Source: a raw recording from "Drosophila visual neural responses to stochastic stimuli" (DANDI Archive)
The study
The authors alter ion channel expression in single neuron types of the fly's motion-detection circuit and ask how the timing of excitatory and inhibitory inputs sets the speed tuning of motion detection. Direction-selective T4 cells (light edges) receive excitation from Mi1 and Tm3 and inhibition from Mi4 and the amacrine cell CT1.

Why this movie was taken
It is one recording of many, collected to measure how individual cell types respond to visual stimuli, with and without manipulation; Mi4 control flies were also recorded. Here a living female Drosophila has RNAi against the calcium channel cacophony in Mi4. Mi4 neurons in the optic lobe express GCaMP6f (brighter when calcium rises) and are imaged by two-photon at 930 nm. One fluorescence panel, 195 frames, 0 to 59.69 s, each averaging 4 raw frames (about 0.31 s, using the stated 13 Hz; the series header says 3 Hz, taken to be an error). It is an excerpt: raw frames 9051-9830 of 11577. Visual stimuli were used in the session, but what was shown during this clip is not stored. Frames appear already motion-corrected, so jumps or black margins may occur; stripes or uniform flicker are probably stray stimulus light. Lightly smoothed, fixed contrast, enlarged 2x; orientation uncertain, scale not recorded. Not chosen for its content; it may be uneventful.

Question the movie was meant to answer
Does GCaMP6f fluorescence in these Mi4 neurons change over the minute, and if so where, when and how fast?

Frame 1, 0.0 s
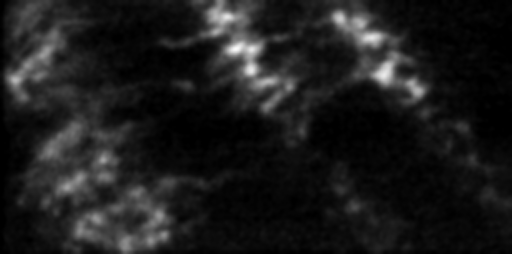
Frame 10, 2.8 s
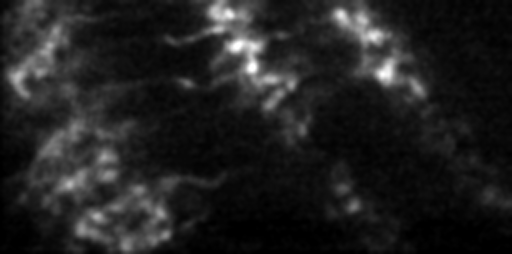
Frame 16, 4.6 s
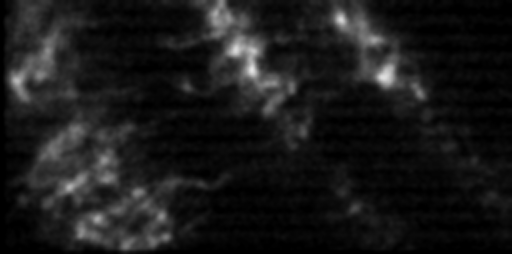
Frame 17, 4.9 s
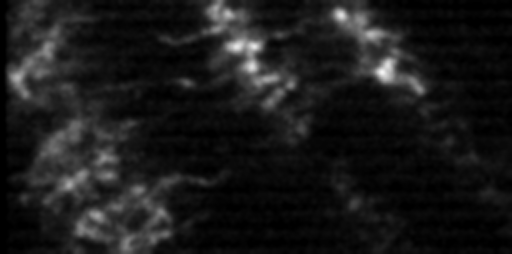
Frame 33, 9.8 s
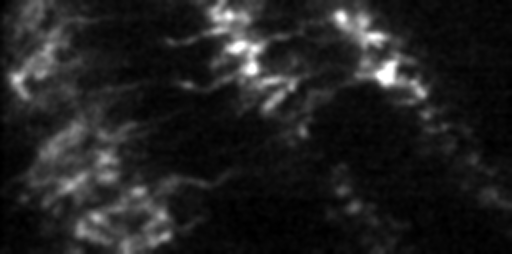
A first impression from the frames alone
Mi4 arbors switch between two sustained levels about every five seconds, in opposite phase to the banding. Seen: arbors rise near 9.5, 19.4, 29.8, 39.6 and 49.8 s and fall from about 4.3, 14.5, 24.9, 34.5, 44.9 and 54.8 s. The dark background hardly changes, so added light cannot explain the gains. Established: Mi4 has slow, sustained responses. Inference: a calcium response locked to an alternating stimulus. It is unresolved whether the raised half is drive by changing light or release from inhibition, and stimulus-locked displacement is not fully excluded.

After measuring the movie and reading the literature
Fly neurons brighten whenever screen light starts fluctuating
In one fly with a calcium-channel knockdown, nearly all imaged Mi4 nerve branches were 7 to 58% brighter during alternate 5-second periods when stray light, probably from the screen, fluctuated irregularly, but of three control flies two showed no regular shift and one shifted the opposite way.

Tests that matter most are missing: no calcium-insensitive label, stimulus log or matched knockdown replicate. The control comparison came out against generality: none of three control flies repeats the sign.

Mi4 cells are inhibitory inputs to the fly's detector of moving light edges. In this one recording, from a fly with a calcium channel knocked down in Mi4, arbors alternate between higher and lower fluorescence on a 10 s cycle. The first reader's observation holds in 8 of 8 regions, by 7 to 58%, in 204 of 206 tiles, and in 6 of 6 cycles for the bright pixels. Two tiles beside the right row do not rise, and 179 of 206 rise in every cycle. Folding on other periods gives about 3%, the true period 11%.

The opposite phase to the banding has a simple account. Bands are row-locked and appear when stray light is steady; in the other half it fluctuates 3.6 times more. Varying and steady light therefore alternate. That the varying light is the dataset's stochastic stimulus is inferred.

The dark background is not wholly still. It rises 76 units close to arbors and 11 far away, against 333 in bright arbors, a gradient expected of scattered fluorescence. Bright and dark pixels correlate at 0.49. A sideways offset of about 0.45 px follows the cycle, and displacement alone explains 17% of variance. Yet displacement-matched frames still rise 11.5%, and fine detail is unchanged. Axial movement lacks a direct test.

Averaging four frames blurs light changes and could help weaken the bands, and sampling could alias a faster stimulus; averaging does not readily make an arbor-specific 10 s level change. Motion correction leaves small jumps, which the matched frames address. The excerpt covers six cycles of one session, and the period in seconds rests on the 13 Hz rate.

A stimulus-locked calcium response is the best reading, about 85%. Its cause is untested: contrast drive, luminance, or release from surround inhibition. Luminance is open because the detector offset is unknown.

All three controls have alternating light fluctuation. One shifts the opposite way in six of six cycles, two are inconsistent. The two other knockdown clips show another stimulus segment, with arbors moving oppositely relative to stray light.

The source paper could not be opened. The nearest paper opened, PMC8891015, shows Mi4 voltage positively correlated with luminance in white noise. What remains new is one fly's mean Mi4 calcium level in varying versus steady light: a real, largely expected response.

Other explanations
Added stray light, <2%: far background rises 11 units, arbors 333; for it, arbors and background co-vary at zero lag (0.51) and bright and dark pixels correlate at 0.49. Stimulus-locked movement, about 9%: for it, the sideways offset, the 17% of variance and the non-uniform pattern; against, displacement-matched +11.5%, unchanged fine detail, 204 of 206 tiles the same sign. Axial movement has no direct test. Gain or laser power, about 2%: tiles of similar brightness range from -5 to +66%, median 10% left vs 24% right. Spontaneous 10 s rhythm, about 2%: phase follows the light for six cycles. Within the favoured account (judgement, untested): contrast drive or luminance about 65%, release from surround inhibition about 30%, knockdown-dependent effect about 5%.

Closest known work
Nearest, opened: PMC8891015, patch-clamp of T4 inputs under 60 Hz binary white noise; Mi4 voltage positively correlated with luminance. Same: Mi4 is driven by varying light. Differs: voltage, spatial noise, and no noise-versus-steady mean level in the passages read. Opened: PMC13211874, GCaMP6f plateaus to light in C2, C3 and Mi1, gray interleaves as noise baseline; not Mi4. Opened: PMC11450186, luminance gain control, no Mi4 passage returned. Not opened: PMC5435463 (T4 input connectome). Left as new: only the mean Mi4 calcium level in varying versus steady light, in one knockdown fly.

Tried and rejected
Stray light as stimulus proxy for an Mi4 temporal filter: delayed coupling in 1 of 4 movies, 0.31 s bins too coarse, null doubtful. Knockdown versus control: 1 against 3 movies with mixed signs, no claim. Fast rise and slow fall: rise near the frame step, fall loosely fitted. My earlier statement that mean stray light is nearly equal in both halves is withdrawn, since the detector offset is unknown. Slow events in control 15982323 do not follow the cycle.

